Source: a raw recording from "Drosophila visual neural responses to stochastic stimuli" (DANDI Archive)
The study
The authors image neurons of the motion-detection circuit in the optic lobe of living fruit flies during visual stimulation, and alter ion channel expression in single cell types to ask how the timing of inputs relates to the speed tuning of motion detection. Mi1 neurons are excitatory medulla inputs to the direction-selective T4 cells.

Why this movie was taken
It is one of many recordings in the collection, from a female control fly with no manipulation listed (Mi1_GC6f); it was not chosen for what it shows and may be uneventful. Two-photon imaging (930 nm) of Mi1 neurons with GCaMP6f, brighter when calcium rises. One greyscale panel. Excerpt of raw frames 2845-3624 of 10105, 4 averaged per movie frame: 195 frames, 0 to 59.69 s, about 0.31 s apart, assuming 13 Hz (the series header says 3 Hz, taken as an error). Averaging hides faster changes. Smoothed by 1 px, fixed contrast, enlarged 2x. Stored frames appear already motion-corrected, so black margins and jumps can occur; bleaching is not corrected. Stripes or uniform flicker are probably stray stimulus light. The stimulus in this clip and the scale are not recorded; orientation may be rotated or mirrored. No label names any structure.

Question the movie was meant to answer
Does the calcium signal of Mi1 neurons change over time in a control fly during a visual stimulus session, and if so where and how?

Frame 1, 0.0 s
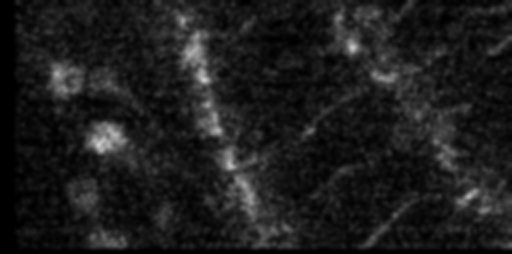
Mi1 neurons, of which there is about one per visual column, carry light-increment (ON) signals through the medulla. Other work shows that photoreceptor input reaches them largely through L1, whose glutamate is inhibitory through the chloride channel GluClα. Brightening lowers this glutamate, and Mi1 depolarises in a graded way. GABAergic inhibition also shapes the response, and deleting GluClα in Mi1 alone leaves ON responses intact, so relief from L1 is only part of the mechanism (PMC6845231). Calcium then enters, driving acetylcholine release onto T4 dendrites in layer M10, where T4 compares inputs of different timing to extract direction. This control recording asks when and where calcium, reported by GCaMP6f, rises during visual stimulation.

The rounded profiles to one side are probably Mi1 cell bodies in the medulla cortex, at least one showing the dim centre expected when GCaMP6f is largely excluded from the nucleus. The neurons send thin neurites across the neuropil, and their branches from neighbouring columns line up into two oblique bands. The band nearer the somata is probably M1; the deeper one may be M5 or M9–10, though thin processes continuing beyond it favour M5.

Signal is present in somata and both bands, strongest in parts of the outer band and one soma, while the deeper arbors, enlarged in the close-up, are mostly dim with a few brighter varicosity-like spots. One frame cannot separate activity from indicator expression or focal depth, so this serves as a reference level, not proof of rest.

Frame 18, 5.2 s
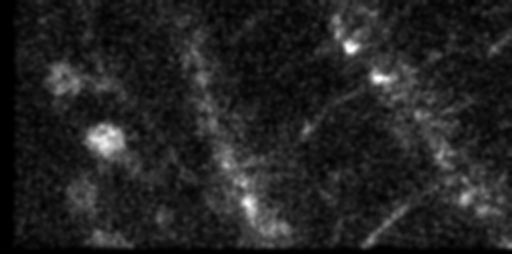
Calcium in the Mi1 population is probably being redistributed among columns rather than rising or falling as a whole. The outer arbors farthest from the lower end of the band stay bright for the first two seconds, then fade stepwise from about 2.5 s to less than half by 4.3–5.2 s. Arbors near the opposite end gain signal instead, one spot ending well above its start. In the deeper band, two varicosity-like spots brighten, first at 3.7 s and clearly by 4.9–5.2 s.

Faint striping, probably stray stimulus light, stops at about 2.2 s, just before these opposite changes begin, so the stimulus may have switched then. Since each Mi1 samples roughly one point in space, local darkening would restore inhibition and let calcium be pumped out in some columns, while others depolarise. The obliquely running neurites suggest that the late deep spots belong to different columns from the fading outer arbors.

The brightest soma also gains about 60% between 3.1 and 4.9 s, so the rise is not confined to arbors, and bleaching or a uniform brightness change cannot explain it. Slight focal drift remains possible, because a thin neurite between the bands fades and returns.

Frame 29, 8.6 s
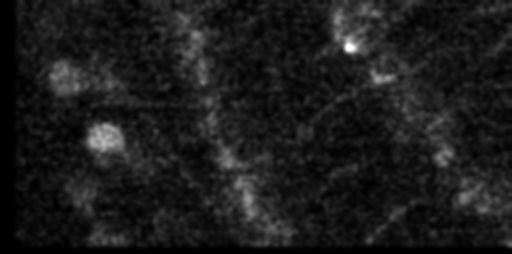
Calcium probably climbs and then falls in a whole set of Mi1 compartments, while a neighbouring arbor stays comparatively steady. The crescent-shaped varicosity brightens until 7.7 s, then loses nearly two-thirds of its signal by 8.3 s. The neurite leading into it, the bright spot in the lower outer band and the brightest soma rise and fall with it, the soma losing about a third. Graded depolarisation that opens calcium channels along a cell, followed by extrusion, would produce such parallel changes, though the soma and arbors are not traced to one neuron. GCaMP6f lags calcium slightly, so the true decline may have begun a little sooner.

Striping that is probably stray stimulus light returns at about 7.7 s, at the moment the fall begins. A change in the stimulus may therefore have ended the depolarisation in these columns.

The adjacent deep varicosity remains bright through 8.6 s, so the two late spots noted earlier are not locked together and probably belong to separate columns. The neurite points toward the part of the outer band that shares the crescent's time course, although continuity is not visible. A focal shift may still exaggerate the fall.

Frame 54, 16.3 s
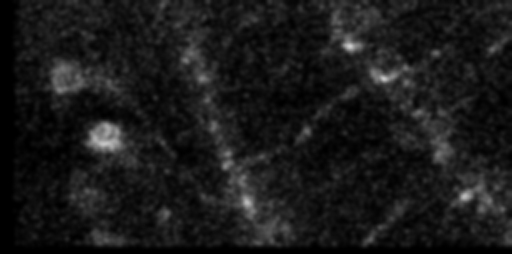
Calcium probably stays low in the crescent-shaped varicosity and the lower outer Mi1 arbors for about five seconds, while other columns are active, and then rises again. The neighbouring deep varicosity brightens at 10.5 s and the far outer arbors at 9.8–11.1 s, when the brightest soma and the crescent are near their lowest. A fall in some columns alongside a rise in others is hard to obtain from uniform dimming.

Tissue movement adds to the loss. By 11.4–12.3 s the somata dim or change outline, the neurites nearly vanish and the deep varicosities blur, so the brain probably moved in or out of the focal plane and the depth of this low is uncertain.

The striping that is probably stray stimulus light stops near 12.9 s. From 14.2 to 14.8 s both arbor layers and the crescent brighten, the crescent to more than twice its level at 13.8 s, and the brightest soma recovers from about 57% to 106% of its average level. Light-driven depolarisation after a stimulus switch could produce this, with returning focus contributing. By 16.3 s much of the outer band has faded, but the crescent stays fairly bright.

A neurite now runs almost continuously from the outer band to the crescent, strengthening the proposed link between them.

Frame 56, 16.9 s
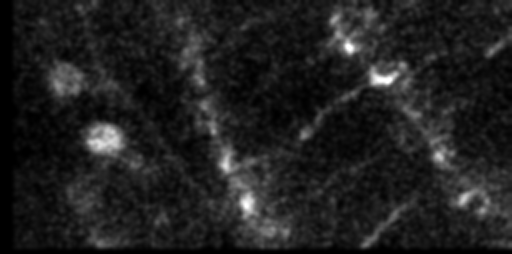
Calcium probably rises in the arbors of several Mi1 neurons at once, most strongly in the deeper layer. Over about 0.6 s the crescent-shaped varicosity brightens in two steps, with the larger one last, ending about 80% higher. Its neighbour, arbors farther along the deeper band and the lower part of the outer band also strengthen, while the far end of the outer band gains little. A shared light increment could do this by relieving inhibition in several columns. The two deep varicosities, which diverged earlier, can therefore also rise together.

The brightest soma gains too, by about 30%, whereas the pale soma hardly changes. The rise is thus larger in arbors, where synaptic input and calcium entry are expected, but is not confined to them. Focus probably contributes: the brightest soma loses its dim centre, several neurites sharpen, and one deep arbor resolves into a ring.

The neurite now visibly joins the crescent, supporting its identity as that arbor's axon, though its stretch near the outer band remains faint.

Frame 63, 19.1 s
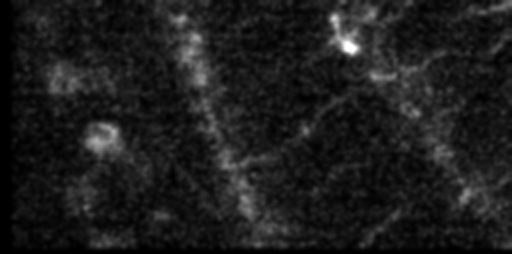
The two neighbouring Mi1 arbors in the deeper layer diverge again, probably because their columns now have different calcium levels. The crescent-shaped varicosity stays fairly bright until 17.8 s, then weakens by 18.5 s and is faint by 19.1 s, while its neighbour brightens from 17.5 s and stays high. The lower outer band and the brightest soma fall with the crescent, whereas the far outer arbors strengthen by 19.1 s.

The same compartments fell together just after 7.7 s, about ten seconds earlier. Striping that is probably stray stimulus light also returns again, near 17.8 s. The repeat suggests that a recurring stimulus switch ends depolarisation in the crescent's column and starts it in the far outer columns, although the pattern shown to the fly is not recorded.

Focus has changed too: the brightest soma regains its dark centre and the pale soma weakens, so part of the drop may be optical.

At 19.1 s the neurite can be followed from the outer band to the crescent and apparently onward to deeper neuropil. This strengthens their link and favours M5 for the crescent's layer, since Mi1 axons are known to continue to M9–10.

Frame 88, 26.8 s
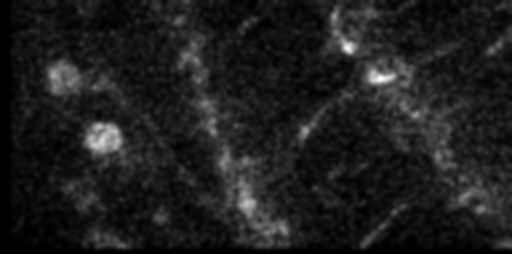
Calcium probably falls across most Mi1 arbors and then returns in a different pattern, with the crescent-shaped varicosity gaining most. Its neighbour stays bright until 21.5 s, when the outer band also brightens, especially its far end. Somata and both arbor layers gain together for a single sample at 23.1 s, probably largely a focal effect. By 24.3 s both layers are dim, and the brightest soma has also lost about 30% since that brief gain. The low therefore does not separate arbors from soma.

The crescent then rises by 25.2 s and peaks at 26.5 s, with its axon and the lower outer band, while the far outer arbors stay weak, as expected if columns receive different light. This is the third rise of the crescent and lower outer arbors, roughly ten seconds after the one at 16.9 s. It follows the end, near 22.8 s, of another five-second spell of probable stray stimulus light, whereas the far outer arbors were bright during that spell.

Focus still contributes: the pale soma turns from a ring to a filled disc, and the crescent's axon sharpens but loses its stretch near the outer band.

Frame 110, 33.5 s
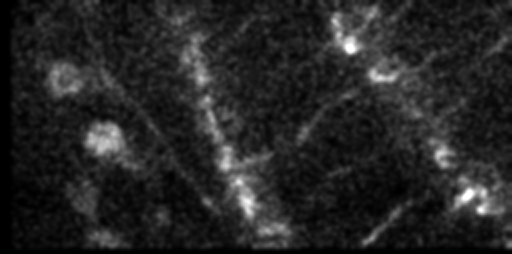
Calcium in the Mi1 population now shows a repeating cycle of about ten seconds, with neighbouring columns at different phases. The crescent-shaped varicosity falls just after 28.0 s, as it did near 8 and 18 s, and the lower outer band and brightest soma fall with it. Its neighbour reaches a high at 28.9–30.2 s and the far outer arbors are strong from 28.6 to 31.7 s, as they were near 10 and 20 s. Probable stray stimulus light appears from about 28.0 to 32.9 s, again starting as the crescent falls. A repeating stimulus that relieves inhibition in some columns while restoring it in others is the simplest explanation.

Both deep varicosities are low at 32.3 s. By 33.5 s they recover together with the lower outer band and, most strongly, arbors at the other end of the deep band. The brightest soma gains about 45%, against more than a doubling in the crescent, so the rise is larger in arbors but includes the soma. Focus contributes, however: at 33.5 s the pale soma regains its dim centre and a long neurite, probably a cell body fibre, sharpens between the cortex and the outer band.

A short process now leaves the outer band toward the crescent's axon, nearly closing the missing stretch and further supporting their continuity.

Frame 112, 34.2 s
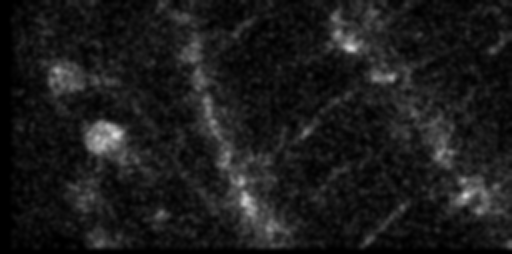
Calcium may be falling in the Mi1 arbors after their shared rise, but a focal shift probably explains much of this change. The arbors at the far end of the deep band, which had gained most, dim stepwise over 0.7 s. The crescent-shaped varicosity, its neighbour and the outer band also weaken, mainly after 33.8 s, while the brightest soma holds its signal. Returning L1 inhibition could produce this arbor-selective fall, and GCaMP6f is fast enough to report it.

Shape changes weaken that reading. The probable cell body fibre nearly disappears by 33.8 s, before most arbors dim, the pale soma loses its dim centre, and the deep arbors change from crisp curves to diffuse patches. Calcium clearance alone would not rearrange these outlines, so the sharp peak at 33.5 s was probably also partly focal.

At 33.8 s the process from the outer band almost meets the crescent's axon, the best evidence yet that they are continuous; by 34.2 s this link is faint again.

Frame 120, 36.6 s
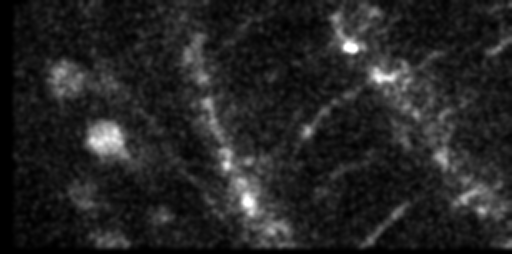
Calcium probably falls and then rises again in several Mi1 arbors, as expected if inhibition returned and a light increment then relieved it. The crescent-shaped varicosity, its neighbour and the lower outer band are weak at 35.1–35.4 s, recover by 35.7 s and are brightest at 36.6 s. The arbors at the other end of the deep band, which led the 33.5 s rise, gain little this time, so the columns taking part differ. The timing fits the ten-second cycle of the crescent and lower outer arbors, whose previous peaks were near 7, 17 and 27 s, and it falls in a spell without the probable stray stimulus light.

The brightest soma gains about half from 35.4 to 36.6 s, so the rise extends to a cell body rather than being confined to arbors. The axon nearly vanishes at 35.1–35.4 s and sharpens by 36.3 s, so refocusing probably exaggerates both the low and the early recovery. Focus alone, however, would not be expected to return the same compartments at this interval.

At 36.3 s the axon runs through the crescent and on into deeper neuropil, the clearest sign yet that this is an intermediate arbor layer, probably M5.

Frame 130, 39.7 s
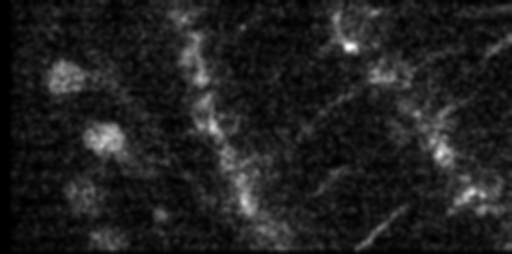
Calcium probably peaks across one group of Mi1 compartments and then falls, while activity shifts toward other columns. The crescent-shaped varicosity and lower outer band peak at 36.9 s and stay high to 37.5 s, with the neighbour, the crescent's axon and the brightest soma also near their highest so far. The crescent then halves between 37.5 and 38.8 s. The brightest outer spot persists until 39.1 s and drops by 39.4 s. Meanwhile the far outer arbors strengthen from 38.2 s, and arbors along the deep band recover at 39.4–39.7 s.

The turnover begins as the probable stray stimulus light returns near 37.8 s, matching the falls near 8, 18 and 28 s. A repeating stimulus that restores inhibition in some Mi1 columns while relieving it in others would explain both directions of change. The brightest soma loses about a third by 39.7 s, in parallel with the crescent's group.

Focus certainly contributes: the pale soma changes from a ring to a filled disc and the axon fades. The short process from the outer band is clear at 37.2–38.2 s and points toward the axon, but a gap remains.

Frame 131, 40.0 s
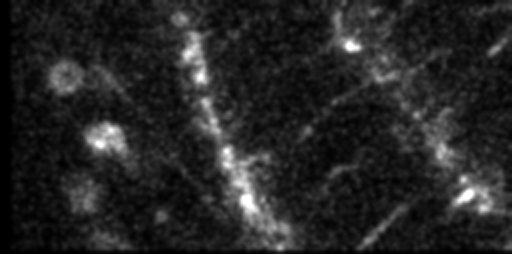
Calcium may rise across the outer Mi1 arbors within about 0.3 s, but a focal shift probably supplies much of this jump. The far outer arbors gain most, by about 80%, the lower outer band by about two-thirds, and arbors at the other end of the deep band by more than half. A light increment relieving inhibition in several columns could do this, and GCaMP6f is fast enough to begin reporting it. The far outer arbors have also been bright near 10, 20 and 30 s, so their rise fits their own ten-second cycle.

However, the outer band also changes from loose loops to a narrow, beaded line, the pale soma turns from a filled disc back to a ring, and the brightest soma gains about a quarter. Calcium entry alone would not redraw those outlines. The fall at 39.7 s was therefore probably partly focal as well.

The deep layer does not follow as a whole: the crescent's neighbour gains, while the crescent itself stays low although the axon through it sharpens. Lower calcium there is likely at this phase of its cycle, but its arbor may also lie outside the new plane. The outer band's side process strengthens, yet its gap from the axon persists.

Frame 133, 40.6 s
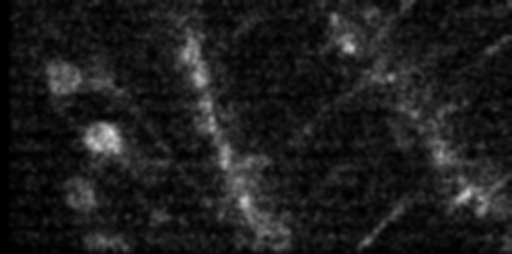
Calcium may fall across most Mi1 arbors here, but tissue moving through the focal plane probably accounts for much of the drop. At 40.3 s the far outer arbors are still bright, while the lower outer band breaks into separate spots and arbors at the other end of the deep band weaken. By 40.6 s the whole outer band, the crescent-shaped varicosity and its neighbour are dimmer. The brightest soma loses less signal, so returning L1 inhibition followed by calcium clearance remains possible, and GCaMP6f can decay substantially in 0.3 s.

However, the pale soma has already turned from a ring into a filled disc by 40.3 s, before most of the loss. By 40.6 s the crescent's axon fades, while other thin processes appear beside the deep band. Calcium clearance alone would not exchange one set of neurites for another. The outer band's brief peak at 40.0–40.3 s was therefore probably partly focal, and its blurred side process adds nothing to the proposed link with the axon.

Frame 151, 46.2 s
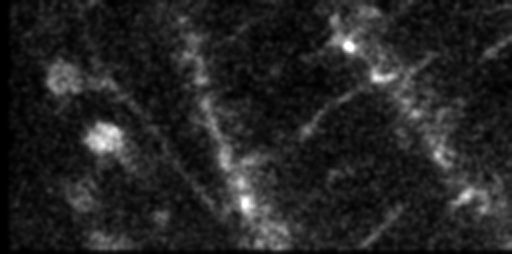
Calcium probably rises in the crescent-shaped varicosity, its neighbour, the lower outer arbors and the brightest soma, while the far outer Mi1 columns lose signal. The crescent gains first at 42.5 s and settles high from 43.4 s; its neighbour jumps at 43.7 s and is brightest at 46.2 s. The lower outer spot nearly doubles over the same period and the brightest soma gains about half. Arbors midway along the deep band also strengthen. The far patch of that band, already strong at 42.5 s, stays high to 45.5 s and weakens only at 46.2 s.

The probable stray stimulus light ends near 43.1 s, and the far outer arbors fade after that time while the crescent's group climbs. This repeats the exchange seen in each earlier ten-second cycle, consistent with a stimulus that alternately relieves and restores inhibition in different columns.

Focus still contributes, since the crescent sharpens from a diffuse patch.

At 44.3–45.2 s the outer band's side process nearly bridges to the crescent's axon, the strongest support yet for their continuity. By 46.2 s a fibre runs from the pale soma to beside the lower outer band, supporting its identity as a cell body fibre, although its column remains uncertain.

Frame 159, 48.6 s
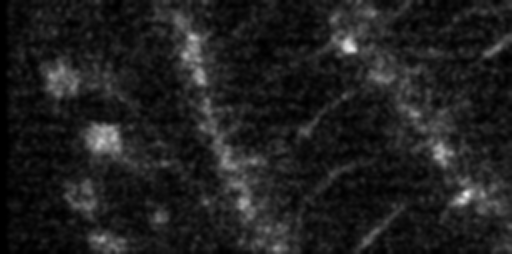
Calcium probably falls in the lower outer Mi1 arbors over about two seconds while it rises in the far outer arbors. The bright lower spot, the crescent-shaped varicosity, its neighbour and the brightest soma all peak at 46.8 s, the lower spot and soma at their highest so far. The lower spot then declines to well under half by 48.6 s, and the brightest soma loses about 40%. The far arbors strengthen at 48.3–48.6 s, so a uniform loss of signal cannot explain the pattern.

The probable stray stimulus light returns near 47.7 s, as in each previous cycle, and the crescent's final drop and the far arbors' rise follow it. Inhibition returning in some columns and easing in others could produce this shift.

The crescent dips at 47.4 s, recovers at 47.7 s and is faint by 48.6 s, whereas its neighbour stays fairly bright. The brief dip is probably partly focal, because the crescent's axon weakens and sharpens alongside it. Focus also contributes to the final drop: the pale soma's fibre fades while another neurite, probably a different column's axon, emerges between the layers.

The outer band's side process persists, but still stops short of the crescent's axon.

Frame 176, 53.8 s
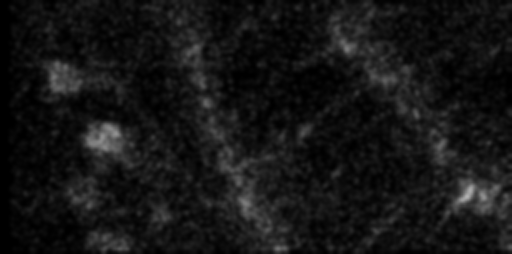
Calcium probably falls across most Mi1 compartments, soma included, while one patch at the far end of the deep band keeps rising and falling. That patch brightens strongly by 49.5 s, varies, drops by 52.0 s, recovers at 52.6–52.9 s and weakens again by 53.8 s. The lower outer spot brightens briefly at 48.9 s, and the outer band's side process strengthens at 49.2–49.8 s. Both then fade, as do the far outer arbors, and none clearly joins the patch's recovery. Light reaching that patch's column alone could relieve inhibition there while other columns clear calcium.

The brightest soma loses more than half its signal by 51.4–51.7 s and only partly recovers by 53.8 s, so the decline is not selective for arbors. For the crescent, lower outer spot and soma it is the low phase of their ten-second cycle, again during probable stray stimulus light, from about 47.7 to 52.9 s. The patch does not follow that cycle. The darker background near 53.8 s may exaggerate the late low, and focus contributes, as the patch's outline changes and the pale soma's fibre reappears at 50.5 s, then fades.

At 52.9 s the outer band's side process runs almost without a break into the crescent's axon, the best evidence yet that they belong to one neuron.

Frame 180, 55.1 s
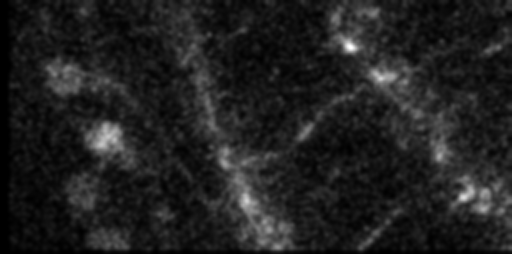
Calcium probably rises in the crescent-shaped varicosity and its neighbour, then in the lower outer Mi1 arbors, as expected if a light increment relieved inhibition in several columns. The neighbour leads, jumping by 54.5 s, dipping at 54.8 s and peaking at 55.1 s, while the crescent climbs more steadily to over twice its level at 53.8 s. The lower outer band strengthens mainly at 54.8–55.1 s. The deep band's far patch, active earlier, does not clearly join the rise, and the far outer arbors stay weak, so the response is not uniform across columns. As before, the crescent and lower outer arbors recover in the seconds after the probable stray stimulus light ends, here near 52.9 s.

At 54.8 s the crescent gains signal even as its axon blurs, which favours calcium over simple refocusing. The last step is less secure, because the axon and other neurites sharpen and the brightest soma gains about 30% over the final 0.6 s.

By 55.1 s the axon can be followed almost unbroken from the outer band to the crescent, with a process continuing deeper. This is the strongest evidence yet for one neuron crossing both layers, and again favours M5 for the deeper band.

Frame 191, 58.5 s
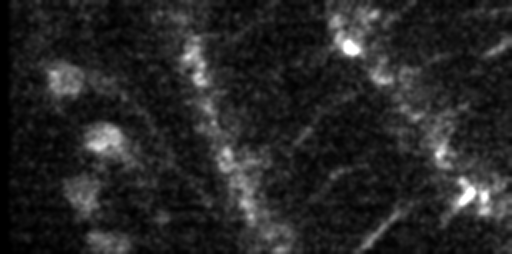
Calcium probably falls across most Mi1 arbors, partly recovers, then rises strongly in a different set of columns. Both arbor layers weaken by 55.7 s. The crescent's neighbour and a lower outer spot rebound at 56.9–57.2 s, with the brightest soma, then dip at 57.8 s. By 58.5 s the neighbour, the far outer arbors and especially the deep band's far patch are bright, each about doubled or more, whereas the crescent and that lower outer spot gain only about a quarter. Because the axon runs obliquely, the far outer arbors and deep far patch probably belong to columns on opposite sides of the crescent's.

The probable stray stimulus light returns near 58.2 s, and the far outer arbors brighten with it, as they did near 8, 18, 28, 38 and 48 s. A stimulus switch that relieves inhibition unevenly across columns could explain this; the far patch did not respond to most earlier switches, so its cause is less clear.

The brightest soma rises and falls by about a fifth during the interval but gains little in the last step, so that rise favours arbors. Focus may exaggerate it: the far patch turns from diffuse to crisp and deeper neurites sharpen, while the crescent's axon fades. That axon clearly enters the crescent at 57.2 s, although its outer-band connection is weaker than at 55.1 s.

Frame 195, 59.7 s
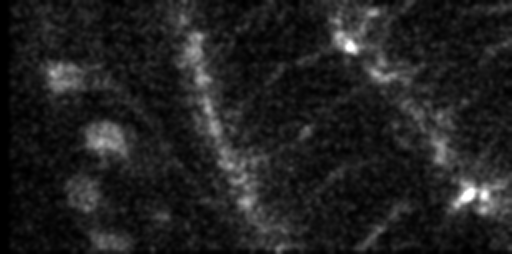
Calcium probably rises further in the far outer Mi1 arbors and then falls, while the deep band's far patch stays high. The far outer arbors climb through 58.8 s, are brightest at 59.1–59.4 s and drop sharply by 59.7 s; the far patch weakens slightly and the crescent's neighbour modestly. Returning inhibition in the far outer columns alone could explain this, but the pale soma turns from a ring to a filled disc and the crescent's axon fades at the same step, so focus probably exaggerates the drop. The earlier rise is better supported, because the brightest soma dims while it happens.

By 59.7 s a separate thin neurite runs to the neighbour, probably its own axon, strengthening the view that it and the crescent belong to different columns.

Overall, Mi1 calcium cycles about every ten seconds, with columns out of phase. The crescent, its axon, the lower outer arbors and the brightest soma fall each time the probable stray stimulus light appears, while the far outer arbors rise. The brightest soma varies nearly threefold, though proportionally less than the crescent. This timing makes a link to the stimulus likely, but what the fly saw is unknown.

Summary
Mi1 neurons carry light-increment signals from L1 through the medulla to T4. In other work, brightening reduces inhibition, glutamatergic from L1 and also GABAergic, and Mi1 depolarises and takes up calcium (PMC6845231). Here, somata, an outer arbor band (probably M1) and a deeper band (probably M5) cycled about every ten seconds for a minute, columns out of phase.

The crescent-shaped deep varicosity, its axon, the lower outer arbors and the brightest soma peaked together near 7, 17, 27, 37 and 47 s, with a weaker crescent peak near 57 s. The far outer arbors peaked about three to four seconds later, near 10, 21, 31, 40, 49 and 59 s. The crescent's neighbour lagged the crescent by a second or more on average, so the two diverged at 19 and 29 s. The deep band's far patch did not follow the cycle and was strongest around 50 s and at the end. Tissue movement blurred most compartments around 11–12 s, and shorter focal shifts recurred throughout.

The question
Yes, the Mi1 signal changes over time, and much of the change is organised. Faint striping, probably stray stimulus light, switched on and off about every five seconds. At each of its six onsets (near 8, 18, 28, 38, 48 and 58 s) the crescent, lower outer arbors and brightest soma fell and the far outer arbors rose. Opposite changes in different columns argue against bleaching, uniform dimming or focus as the main cause of this rhythm.

Two other control flies show the same ten-second rhythm and striping, with calcium in their brightest structures peaking about five to six seconds after the striping's peak. A third control shows no such ten-second rhythm. This makes a stimulus-locked response likely, but the stimulus is not recorded, so the movie cannot show whether the striped epochs were brighter or darker for a given column. Faster changes shared by nearly all compartments, such as at 23.1 and 33.5 s, probably include much focal movement.

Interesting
First, neighbouring columns responded at different phases. A pattern that brightens some points in space as it darkens others, or surround inhibition, could do this. Confident about the timing, unsure of the cause; mapping each receptive field with known stimuli would separate these.

Second, the brightest soma followed the crescent and lower outer arbors closely (correlations of 0.8–0.9) and varied nearly threefold, so calcium was not confined to arbors. They may belong to one neuron or to columns with similar input. Moderately sure, since shared movement adds to the correlation; sparse labelling with a calcium-insensitive red marker and fast volume imaging would test it.

Third, the far patch ignored the cycle, yet brightened strongly near 50 and 58.5 s. It may view a part of the scene with different timing, or be carried into focus. This is a guess; volume imaging with the red marker while filming the fly's behaviour would test it.

